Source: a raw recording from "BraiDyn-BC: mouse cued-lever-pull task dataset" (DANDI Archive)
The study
25 water-restricted, head-fixed mice learned over 15 sessions to pull a lever with the right forelimb within 1 s of a tone and hold it for water, while the dorsal cortex was imaged.

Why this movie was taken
It is one of many sessions collected to relate cortex-wide activity to movement and learning; this excerpt was not chosen for its content. Female VGluT1-Cre::Ai162 mouse VG1-GC#73, awake, day 14. GCaMP6s in excitatory neurons reports population calcium, not single cells, through intact skull. Left panel: blue-excited fluorescence. Right: blue minus violet dF/F, black -5.2% to white +28.7%, against each pixel's 25th percentile in this clip; brighter means more active, but some blood-flow signal remains on vessels. Olfactory bulbs top, visual cortex bottom, left hemisphere left. 199 frames, 0-59.4 s, about 0.3 s each (9 raw frames averaged), so faster events blur. Spatial scale not recorded. Tones: 3.9, 14.8, 30.4 s (pull too short), 19.7, 41.1 s (missed), 45.2 s (success; water 45.4 s). Lever bouts: 4.0-4.7, 7.5-8.5, 10.7, 15.1-16.3, 21.6-23.3, 26.1-26.5, 30.5-31.5, 34.1, 36.9-37.1, 45.3-49.6, 52.4-55.0, 56.2-59.4 s. Licks: 4.2-4.8, 15.5-15.7, 26.3-26.6, 30.8-31.5, 36.9-37.1, 45.5-47.5, 52.9-53.8 s.

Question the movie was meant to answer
Does activity across dorsal cortex change around tones, pulls, licks and water, and if so where and when?

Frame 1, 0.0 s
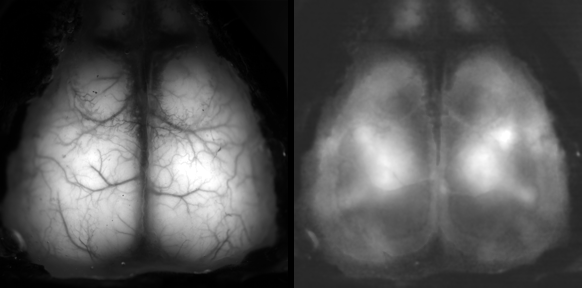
Excitatory neurons across the mouse's dorsal cortex are filmed together here. Frontal motor areas plan and drive movement, the somatosensory areas behind and lateral to them receive touch and limb feedback, and retrosplenial and visual cortex lie further back. Long-range and callosal axons link these areas, so one movement can engage many of them in both hemispheres. Firing lets calcium into these cells and GCaMP6s brightens, with a slow decay; each pixel pools many cell bodies and much neuropil, while overlying vessels absorb light as dark branches. The experiment asks how this network responds as a trained mouse hears a tone, pulls with the right forelimb, whose main cortical control lies in the left hemisphere, and licks for water.

The cortex is already active, although no tone, pull or lick is logged yet. Calcium is highest in both hemispheres over a central territory that probably includes limb and trunk somatosensory cortex, with an especially strong focus at its anterolateral edge on the right. Medial frontal cortex and much of the visual region are lower, and the olfactory bulbs are moderately raised. This regional pattern suggests unlogged body movement or a posture shift, perhaps begun before the clip, but spontaneous activity could also produce it.

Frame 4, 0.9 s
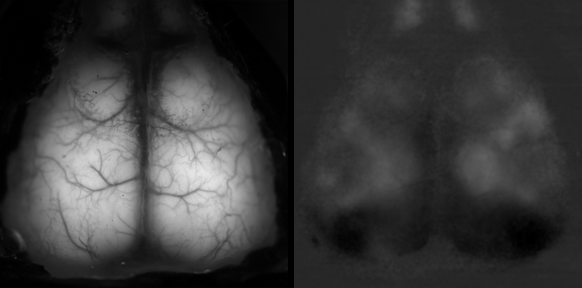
The cortex is coming down from the opening active state, with no tone, lever movement or lick logged. Calcium falls steadily in both hemispheres, by about four fifths in limb cortex within 0.9 s, as expected if excitatory firing drops and pumps and exchangers clear calcium while GCaMP6s slowly releases it. The central, probably limb and trunk somatosensory, territory keeps a weak bilateral remnant, stronger on the right. The intense right anterolateral focus fades, leaving relatively more signal just lateral to it, possibly in face or forelimb cortex.

The decline is not uniform. Lateral visual cortex on both sides sinks below its own 25th-percentile level, while a medial patch in left posterior cortex lingers before fading. Visual neurons may be entering a quiet phase, although incompletely corrected blood-volume changes could deepen the dip. The olfactory bulbs fall much less, by about a third, so this is not a field-wide light change. The end of an unlogged movement or of a spontaneous burst would both fit. The body-load sensor averages only half its session mean over the first 2 s, so any such movement was small or already ending.

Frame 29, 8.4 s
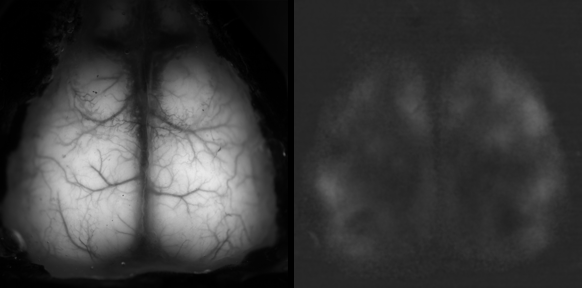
The cortex has gone through one large bilateral activation around the failed tone trial, and now shows a much weaker, differently placed pattern during an uncued lever bout. Before the tone it is not silent: limb cortex rebounds weakly at 1.8 s, and at 3.0 s again, most in left forelimb cortex, before the whole surface sinks by 3.9 s, with lateral visual cortex lowest. By 4.8 s, just after the short pull and licking, calcium is high across frontal and central cortex on both sides, strongest in probable limb somatosensory territory, while visual cortex stays low. Tone, pull and licks fall within a second, so their contributions cannot be separated; bright midline vessels mark residual blood-flow or motion signal. The pattern closely resembles the opening state, which keeps an unlogged movement likely there.

Most of the signal is gone by 6.0 s, and by 7.2 s the cortex is quiet except for posterior patches, stronger on the left. At 8.4 s, late in the lick-free bout, left medial frontal cortex, probably secondary motor, and lateral areas are modestly raised, but central cortex is not. Lever movement alone therefore need not recruit the wide response; licking, vigour or posture may add it.

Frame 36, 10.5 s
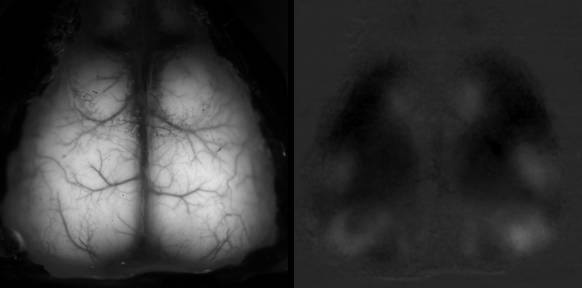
The cortex fires a brief, wide bilateral burst as the uncued lever bout ends, then falls below its resting level. By 8.7 s, just after the logged release at 8.5 s, calcium has jumped in both hemispheres, including visual cortex, and is strongest laterally. Visual cortex drops first, at 9.0 s, while central cortex is still rising. By 9.6 s the remnant is mainly paired foci, probably hindlimb or trunk somatosensory cortex, and a right anterolateral patch. Limb return or a posture shift could drive this. No tone or lick is logged nearby, so licking is not required for wide recruitment.

By 10.5 s lateral frontal and central areas are deeply low, probably from reduced firing, though delayed blood-volume changes after the burst may deepen the dip. Paired medial frontal, lateral and visual patches are raised meanwhile. The medial pair, possibly secondary motor cortex, could reflect preparation for the 10.7 s bout, but frame averaging prevents ordering them.

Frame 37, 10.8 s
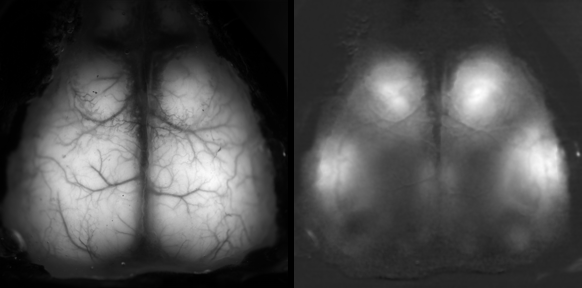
Both hemispheres switch abruptly from the trough into a new active pattern, centred on medial frontal and lateral cortex, around the very brief uncued pull at 10.7 s. Calcium there jumps from near baseline to about 25% within one frame. The weak paired patches at 10.5 s lie close to where the strongest calcium now appears, so excitatory neurons there were probably already being recruited. Central limb and trunk territory only recovers to slightly above rest, and visual cortex stays weak, so this is not a repeat of the 8.7 s burst.

The frontal pair is probably secondary motor cortex and the lateral pair probably whisker or face somatosensory cortex. In other mice whisker sensory and motor cortex innervate each other, and silencing whisker motor cortex suppresses the start of whisking (PMC5196025, PMC10860602), so an unlogged facial movement alongside the pull is plausible. It is not secure, because whisking lowered the firing of more barrel-cortex units than it raised there (PMC10860602). The near symmetry argues against a purely right-forelimb command, and no tone or lick is logged nearby. Recovery within about 0.3 s makes slow blood-volume change alone an unlikely cause of the earlier dip.

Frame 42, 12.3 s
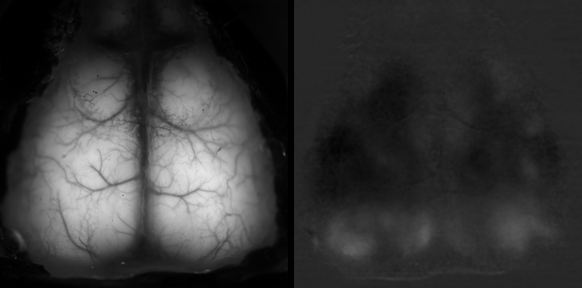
The frontal and lateral burst collapses after the brief pull, and activity passes through central and anterolateral cortex before only posterior patches remain. By 11.1 s the paired frontal and lateral foci have dropped by nearly half while central limb and trunk territory has risen a little, more on the left. This fits limb or postural feedback, or spread through corticocortical axons, but frame timing cannot separate them. By 11.7 s the main survivors are the right anterolateral focus, possibly face or forelimb cortex, a weaker left central strip, and left visual cortex.

Posterior cortex then goes its own way. The left visual patch is already raised at 11.7 s, dips, and by 12.3 s has sharpened into two, while a lateral patch on the right has risen to match it. Frontal and lateral cortex meanwhile sink below rest, most deeply on the left. A similar posterior remnant followed the tone trial, so visual neurons may regain activity as movement-related drive ends. Falling firing probably explains the dip, with blood-volume change possibly adding to it. No tone, pull or lick accompanies this shift.

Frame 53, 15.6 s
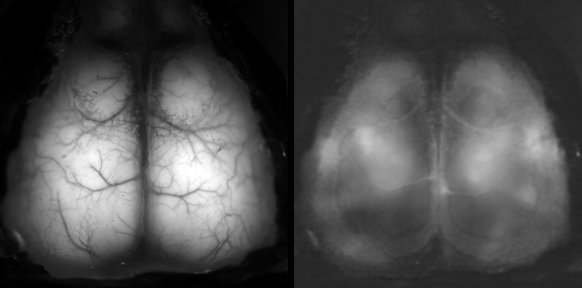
The cortex enters its second tone-trial activation, repeating much of the first. By 15.6 s, during the short pull and licks, calcium is high bilaterally across frontal cortex and strongest in probable limb somatosensory and anterolateral, possibly face, cortex. Visual cortex stays lower, notably on the left, and bright vessels again mark residual blood-flow or motion signal. The similarity to 4.8 s suggests a repeatable movement-related state, though tone, pull and licks still overlap.

Before the tone, medial frontal cortex activates without any logged event, joined by lateral and paired midline, probably retrosplenial, areas at 13.5 s. This weakens the earlier idea that the medial pair signals preparation for a pull. Activity collapses within 0.3 s, then frontal and lateral cortex sink well below rest by 14.4 s while a right visual patch brightens. At 15.0 s, just after the tone, medial frontal cortex has partly recovered, which could be a tone response, pull preparation or spontaneous rebound.

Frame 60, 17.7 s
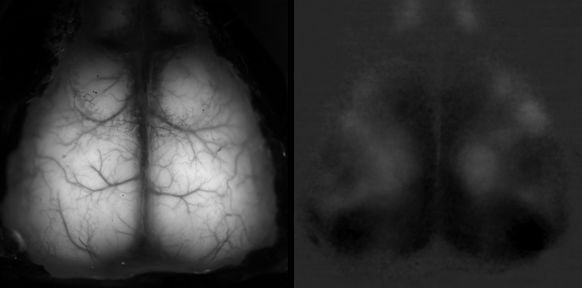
The limb and trunk somatosensory territory stays strongly active after licking stops at 15.7 s and the lever bout ends at 16.3 s, so neither is needed to sustain it. Calcium there rises further at 15.9 s. On the left its peak then shifts from the anterolateral part, probably forelimb, to a posteromedial focus, probably hindlimb or trunk, at 16.8 s, matched on the right. Postural adjustment or whole-body movement could drive this, though slow GCaMP6s decay prolongs the signal.

From 16.8 to 17.7 s the whole network drops. Medial frontal and visual cortex go to or below rest by 17.4 s, and lateral visual cortex sinks deepest, leaving weak central foci and a right anterolateral patch. Reduced firing probably starts this, with delayed blood-volume increase possibly deepening the trough. The olfactory bulbs, which brightened late in the active state, peak around 17 s and fade more slowly than cortex, perhaps reflecting sniffing. The cortex now resembles 0.9 s, which weakens the earlier idea that visual activity generally returns as movement-related drive ends.

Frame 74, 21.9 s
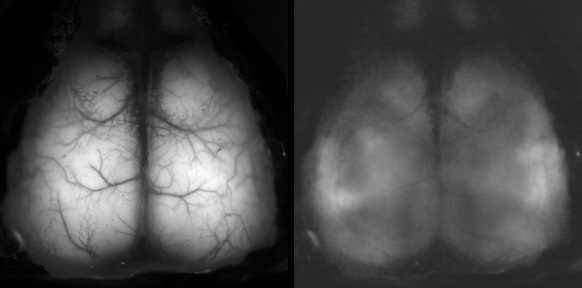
The cortex misses its third tone with only a weak, late response, then fires broadly two seconds later when the mouse moves the lever uncued. From the trough, medial frontal cortex begins recovering at 18.3 s, the right ahead, and by 19.2 s the paired frontal and lateral areas are strongly active, with weaker central foci. No event is logged then and body load is low, so this recurring pattern again looks internally generated or linked to unlogged whisking. It is already fading before the 19.7 s tone and has collapsed by 19.8 s. At 20.4-20.7 s weak hindlimb or trunk foci, mainly left, and a frontal-lateral rim, strongest in right anterolateral cortex, rise by several percent. This could be a late tone or postural response, or chance timing. Poor engagement could explain the miss, but one trial cannot show that.

By 21.9 s, early in the lick-free bout, calcium is high bilaterally, visual cortex included, and strongest in probable whisker and face cortex. The symmetry suggests whisking or arousal accompanying the pull. This resembles 8.7 s, so that wide, laterally weighted state is not specific to lever release.

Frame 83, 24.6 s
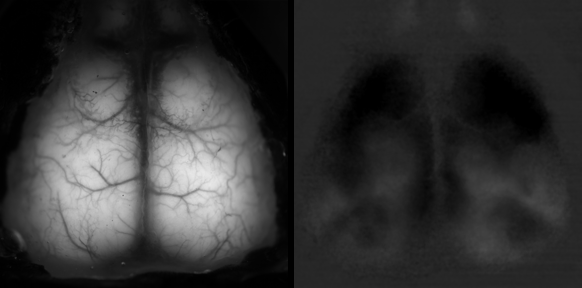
The cortex shifts from face-weighted to body-weighted activity during the lick-free lever bout, then shuts down after release at 23.3 s. By 22.2 s calcium has spread across both hemispheres, visual cortex included, while the posterior lateral foci, probably whisker cortex, stay strong. By 22.8 s paired hindlimb or trunk somatosensory foci are equally intense and the olfactory bulbs brighten. The body-load sensor runs at nearly three times its session average from 22 to 24 s, so whole-body effort, with whisking and sniffing possible, fits this sequence; arousal might explain the strong visual activity. Licking is clearly not needed for a sustained, wide response.

Frontal cortex leads the decline: its anterolateral part is already weakening at 22.8 s, while central foci peak and remain strong through 23.7 s, after release. Sensory feedback may therefore outlast motor drive. Limb, whisker and visual signal then falls by roughly half in each frame, to about 12% at 24.0 s and 5% at 24.3 s. By 24.6 s frontal cortex is deeply below rest, with retrosplenial cortex also low and faint central and posterolateral remnants, stronger on the right. Reduced firing probably drives the fall, with delayed blood-volume increase possibly deepening it.

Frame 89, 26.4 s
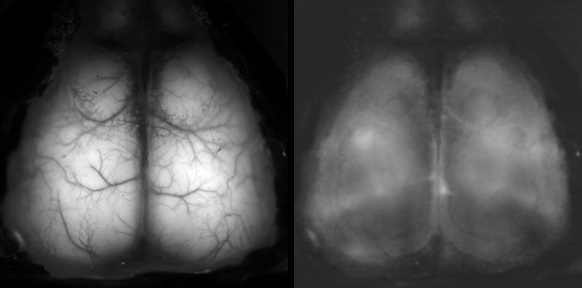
The cortex builds up to an uncued pull with licking and reaches the same broad state as in the tone trials, so neither a tone nor water is needed to produce it. Medial frontal cortex recovers first, with the left ahead at 25.2 s while right anterolateral cortex is still deeply low. By 25.8 s paired frontal and lateral areas are active, but central limb territory remains a trough. That territory fills only at 26.1 s, as the lever bout begins, and strengthens by 26.4 s during licking, with a bright left focus, probably forelimb cortex.

This order fits preparation or whisking first, then limb drive and feedback. The left focus could reflect the right-forelimb pull, although the response is bilateral. The same frontal-lateral pattern earlier occurred without a pull, so it may signal arousal rather than a specific plan. Visual cortex again stays lower, unlike in the lick-free bout at 22 s; bright midline vessels suggest residual blood-flow or motion signal.

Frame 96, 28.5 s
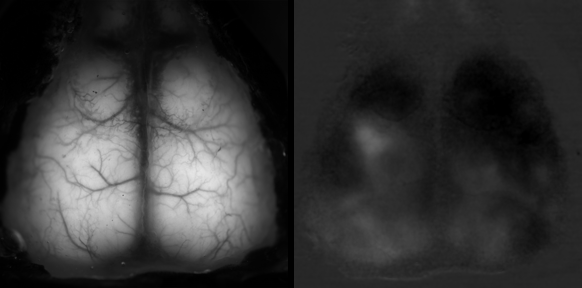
The limb and trunk somatosensory territory outlasts the uncued pull and licking, then narrows to a one-sided focus. Hindlimb or trunk calcium keeps rising through 26.7-27.0 s, just after lever release and the last lick, while medial frontal cortex is already fading. This again fits sensory feedback or postural adjustment outlasting motor drive, with slow GCaMP6s decay adding to the tail.

By 27.6 s frontal cortex has lost most of its signal, but limb cortex only about a third from its peak. Visual areas then brighten on both sides at 27.9 s, more on the left, as limb activity falls, so a posterior rebound follows some active states but not all. Frontal cortex sinks below rest by 28.2 s and deeper by 28.5 s, especially on the right, where the anterolateral focus also disappears.

The left focus, probably forelimb cortex, persists at 28.5 s while its right counterpart is low. Because neighbouring signal decays faster, continued local firing is likely, perhaps from unlogged right-paw movement or contact. Reduced firing probably drives the frontal trough, with blood-volume change possibly contributing.

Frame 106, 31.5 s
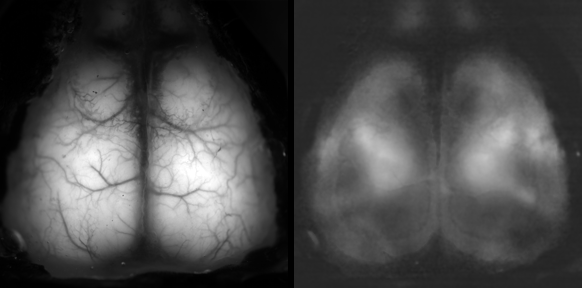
The cortex moves from its post-movement trough into preparation-like activity before the fourth tone, then repeats the broad state of the earlier pull-and-lick events. The left forelimb focus is gone by 29.1 s, so its extra firing was brief. Medial frontal cortex recovers while right anterolateral cortex stays deeply low, and a second trough forms in paired central limb areas, deepest at 29.4-29.7 s. Limb cortex thus troughs after frontal cortex, as it had fallen after it; reduced firing or delayed blood-volume increase could each do this.

By 30.0 s medial frontal, lateral and left visual areas are active around that trough. The tone comes at 30.4 s, so it cannot have caused this. The pull starts about 0.1 s after the tone, unusually fast for a cued reaction, so the mouse was probably already preparing or moving.

Central cortex fills by 30.6 s, and limb somatosensory territory dominates by 31.5 s during pulling and licking, while medial frontal cortex lags relatively low. This fits limb feedback taking over, with the olfactory bulbs' rise perhaps reflecting sniffing.

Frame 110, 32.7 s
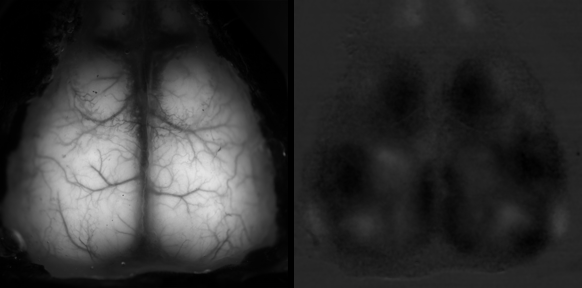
The cortex shuts down in steps after lever release and the last lick, both at 31.5 s. The broad state weakens by about a fifth by 31.8 s, most in forelimb cortex, then falls steeply by 32.1 s, leaving paired limb or trunk foci and anterolateral strips, stronger on the right. Medial frontal cortex, already the weaker part of the active state, sinks below rest by 32.4 s, again before limb cortex. This fits motor drive ending before feedback or postural activity, though slow GCaMP6s decay extends the tail.

By 32.7 s the trough also includes probable whisker cortex on both sides and paired retrosplenial strips. Reduced firing probably starts it, with blood-volume increase possibly deepening it. A weak left central focus outlasts its right partner, as at 28.5 s, perhaps reflecting residual right-limb feedback.

Visual cortex divides: its right lateral part drops deeply by 32.4 s, then paired posterior patches brighten at 32.7 s. The posterior rebound is therefore local, and can follow a visual dip.

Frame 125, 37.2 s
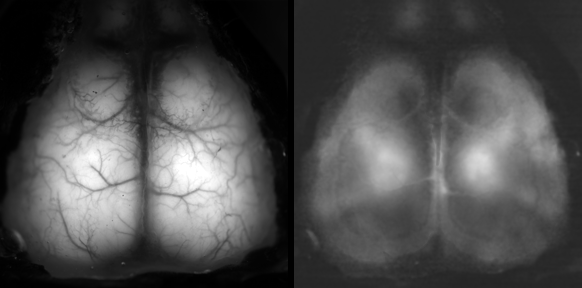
The cortex gives only a weak, diffuse response around the brief lick-free pull at 34.1 s, then passes through the frontal-lateral pattern into the broad body-weighted state of the next pull with licking. At 33.6 s the right frontal-lateral cortex is deeply low while a left lateral patch, probably whisker cortex, is active. Retrosplenial cortex is already rising by 33.9 s; by 34.2 s calcium is modestly up in lateral, retrosplenial and visual areas but hardly in central limb territory, and it is gone by 34.8 s. The similarly brief 10.7 s pull came with strong frontal-lateral activity, so pulling itself does not set the response; vigour or whisking may.

From a deep trough at 35.1 s, medial frontal and posterolateral visual pairs recover by 35.7 s. At 36.0 s medial frontal and lateral pairs are strongly active, with no logged event, around limb cortex that is still low. Central cortex has filled by 36.6 s, before the 36.9 s bout, so lever feedback is an unlikely cause; motor drive or unlogged bracing could start it. By 37.2 s hindlimb or trunk foci dominate almost symmetrically, while medial frontal cortex lags, suggesting whole-body effort. Bright vessels again signal residual blood-flow or motion.

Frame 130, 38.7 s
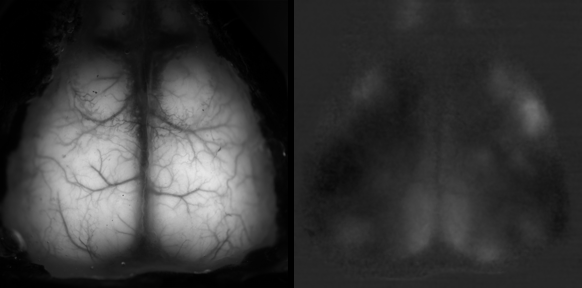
The cortex shuts down after the lever release and last lick at 37.1 s, and activity hands over to posterior midline cortex. Hindlimb or trunk somatosensory foci stay strong through 37.5 s while the bright midline vessel signal fades, so that vessel artefact does not explain them. By 37.8 s medial frontal cortex is back at rest and by 38.1 s below it, while the foci decline more slowly, again consistent with feedback or postural activity outlasting motor drive, plus slow GCaMP6s decay. They are nearly gone by 38.4 s.

Visual cortex rebounds at 38.1 s, led by a right posterior spot, and then weakens as paired, probably retrosplenial, strips emerge and strengthen by 38.7 s. Retrosplenial cortex sank after the 23 s and 31 s bouts, so post-movement states vary. Visual input through known visual-retrosplenial connections, or spontaneous activity, could drive the rise. The right anterolateral focus, possibly face cortex, brightens slightly again between 38.4 and 38.7 s, which suggests renewed firing, not just lingering indicator. Left lateral cortex meanwhile falls deeply below rest.

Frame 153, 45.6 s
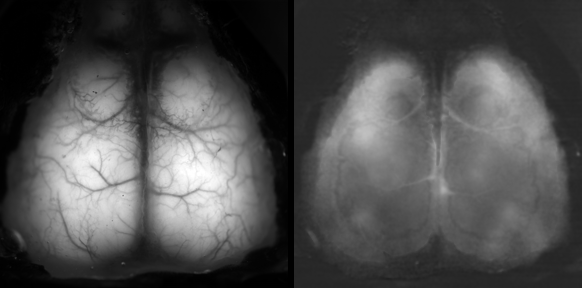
The cortex gives only a brief, weak response around the missed tone at 41.1 s, but engages fully in the rewarded trial. Before that tone, visual cortex brightens strongly on both sides at 40.2 s, with right anterolateral and midline retrosplenial cortex, without any logged event. At 41.1 s both central limb territories and left visual cortex are deeply low. By 41.4 s calcium has risen across nearly the whole cortex, by about 4% on average and most strongly at the retrosplenial midline, and by 42.0 s only visual areas remain raised. A tone response, arousal or a tone-evoked whisker twitch, which tones can trigger in other mice (PMC13326863), could cause it, but cortex also rises without tones.

At 43.2 s the paired frontal, lateral and visual pattern returns with no logged event and little body load, supporting internal generation or unlogged whisking. By 44.4 s frontal cortex is below rest and right visual cortex dominates, so that burst did not simply build into the pull.

At 45.3 s, as the pull begins 0.1 s after the tone, frontal and anterolateral cortex are active while central limb territory is still below rest, as expected if motor drive precedes limb feedback. By 45.6 s, with pull, water and licks overlapping, calcium is high everywhere, strongest in frontal-lateral cortex and a left focus, probably forelimb cortex driving or sensing the right paw. Reward cannot be isolated, because similar unrewarded states occurred earlier; bright vessels mark residual blood-flow or motion signal.

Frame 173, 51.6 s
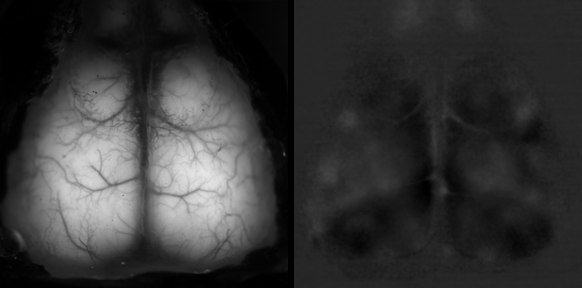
The rewarded pull settles into a sustained body-weighted state, the longest in the clip so far. By 46.5 s frontal activity has dropped, while calcium is intense in paired hindlimb or trunk somatosensory foci and their forelimb extensions. The foci stay at about 25% through 48.6 and 49.5 s, after licking stops at 47.5 s, and the active zone spreads into anterolateral and posterolateral bands. GCaMP6s decay cannot explain several seconds of signal, so these neurons must keep firing, probably from lever holding with symmetrical bracing; the body-load sensor runs at about two and a half times its session average from 46 to 50 s. The olfactory bulbs also brighten, perhaps with sniffing after water.

The foci hold undiminished to 50.4 s, 0.8 s after release, suggesting that postural activity outlasted the hold. They are then weaker but substantial at 50.7 s, when lateral frontal cortex is slightly below rest, and fall steeply until they almost vanish by 51.6 s. Visual and retrosplenial cortex end low, probably through reduced firing, with blood volume possibly contributing.

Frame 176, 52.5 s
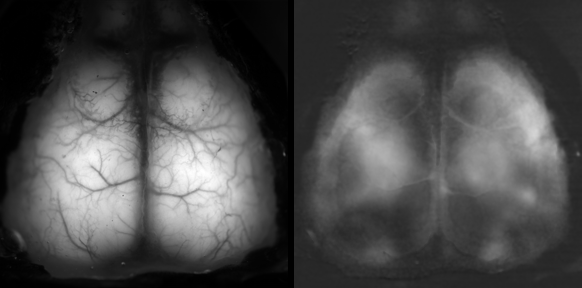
The cortex switches from its post-hold trough back to the broad movement state as an uncued lever bout begins at 52.4 s, with licking still 0.4 s or more away. The right anterolateral focus, possibly face or mouth cortex, is already rising at 51.9 s while visual cortex remains deeply low. By 52.2 s calcium has climbed bilaterally along the frontal-lateral rim and in central limb territory, and both strengthen by 52.5 s. Lever feedback cannot explain the early focus, so orofacial or motor preparation, or unlogged movement, probably starts it; averaging blurs what follows.

This time the paired medial frontal pattern does not lead, and the posteromedial part of frontal cortex stays relatively low, so the route into the broad state varies. Left central cortex becomes stronger than right, consistent with right-forelimb control. Most of visual cortex lags, but paired posterior patches and a right posterolateral spot brighten, perhaps through arousal or local sensory input.

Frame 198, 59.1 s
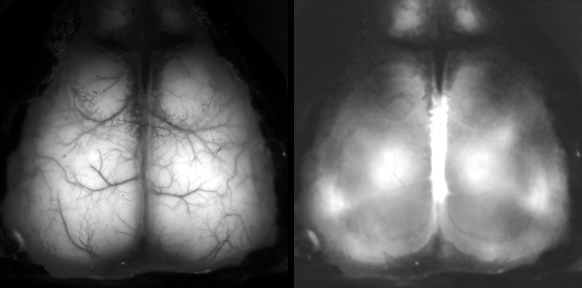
The cortex passes from a lick-and-pull state to a sustained body- and whisker-weighted one. Activity peaks at 53.1 s, just after licking starts, when paired anterolateral foci and limb territories reach 25% or more and medial frontal cortex, which had lagged, reaches over 20%. At 53.7 s, during both actions, foci and limb areas are still intense. By 54.6 s, after licking stops at 53.8 s but with the lever bout continuing, the anterolateral foci are gone while the limb foci remain, supporting a mouth or face role for the former. The earlier left bias is also gone, suggesting whole-body effort, and the body-load sensor stays near three times its session average from 54 to 58 s.

Limb activity weakens but persists between bouts at 55.8 s, as lateral frontal cortex falls slightly below rest, while posterolateral foci, probably whisker cortex, stay raised. These strengthen during the lick-free bout through 57.9 s, with visual cortex rising, resembling the 22 s bout; whisking and arousal could drive this.

By 59.1 s limb, whisker and olfactory signals climb further, perhaps with vigorous movement and sniffing. The saturated midline, seen also at 53.1 s, is probably the sagittal sinus. It brightens in the raw fluorescence too, so less absorbing blood or brain displacement is likely, and nearby signal may be inflated.

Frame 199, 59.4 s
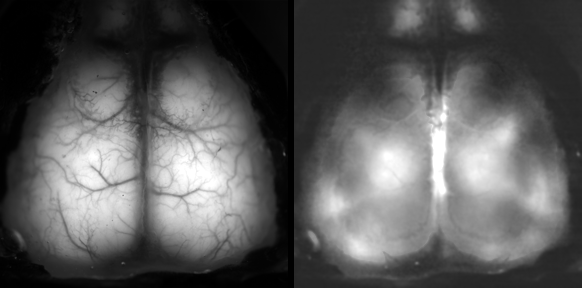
The cortex ends the clip still in its body-weighted state, with limb somatosensory neurons active while probable whisker cortex begins to fade. Paired hindlimb or trunk foci hold nearly steady, dimming slightly on the right. Calcium edges up in the right anterolateral extension, probably forelimb cortex, while the left one is unchanged. That side does not control the lever paw, so bracing or movement of the left forelimb is more likely than right-paw drive. The posterolateral whisker foci dim on both sides, so limb and whisker activity can separate within a shared active state, perhaps as whisking slackens. A left posterior visual patch brightens, through local input or arousal.

The midline sinus signal shrinks while the limb foci persist, making it less likely that this artefact explains them. The lever bout is logged to the clip's end, so its aftermath is unseen. Across the clip, limb-cortex calcium follows body load closely (r about 0.9 over 2 s bins), whereas tones without a pull bring only small rises; overlapping actions and the single reward leave specific tone, lick or water effects unresolved.

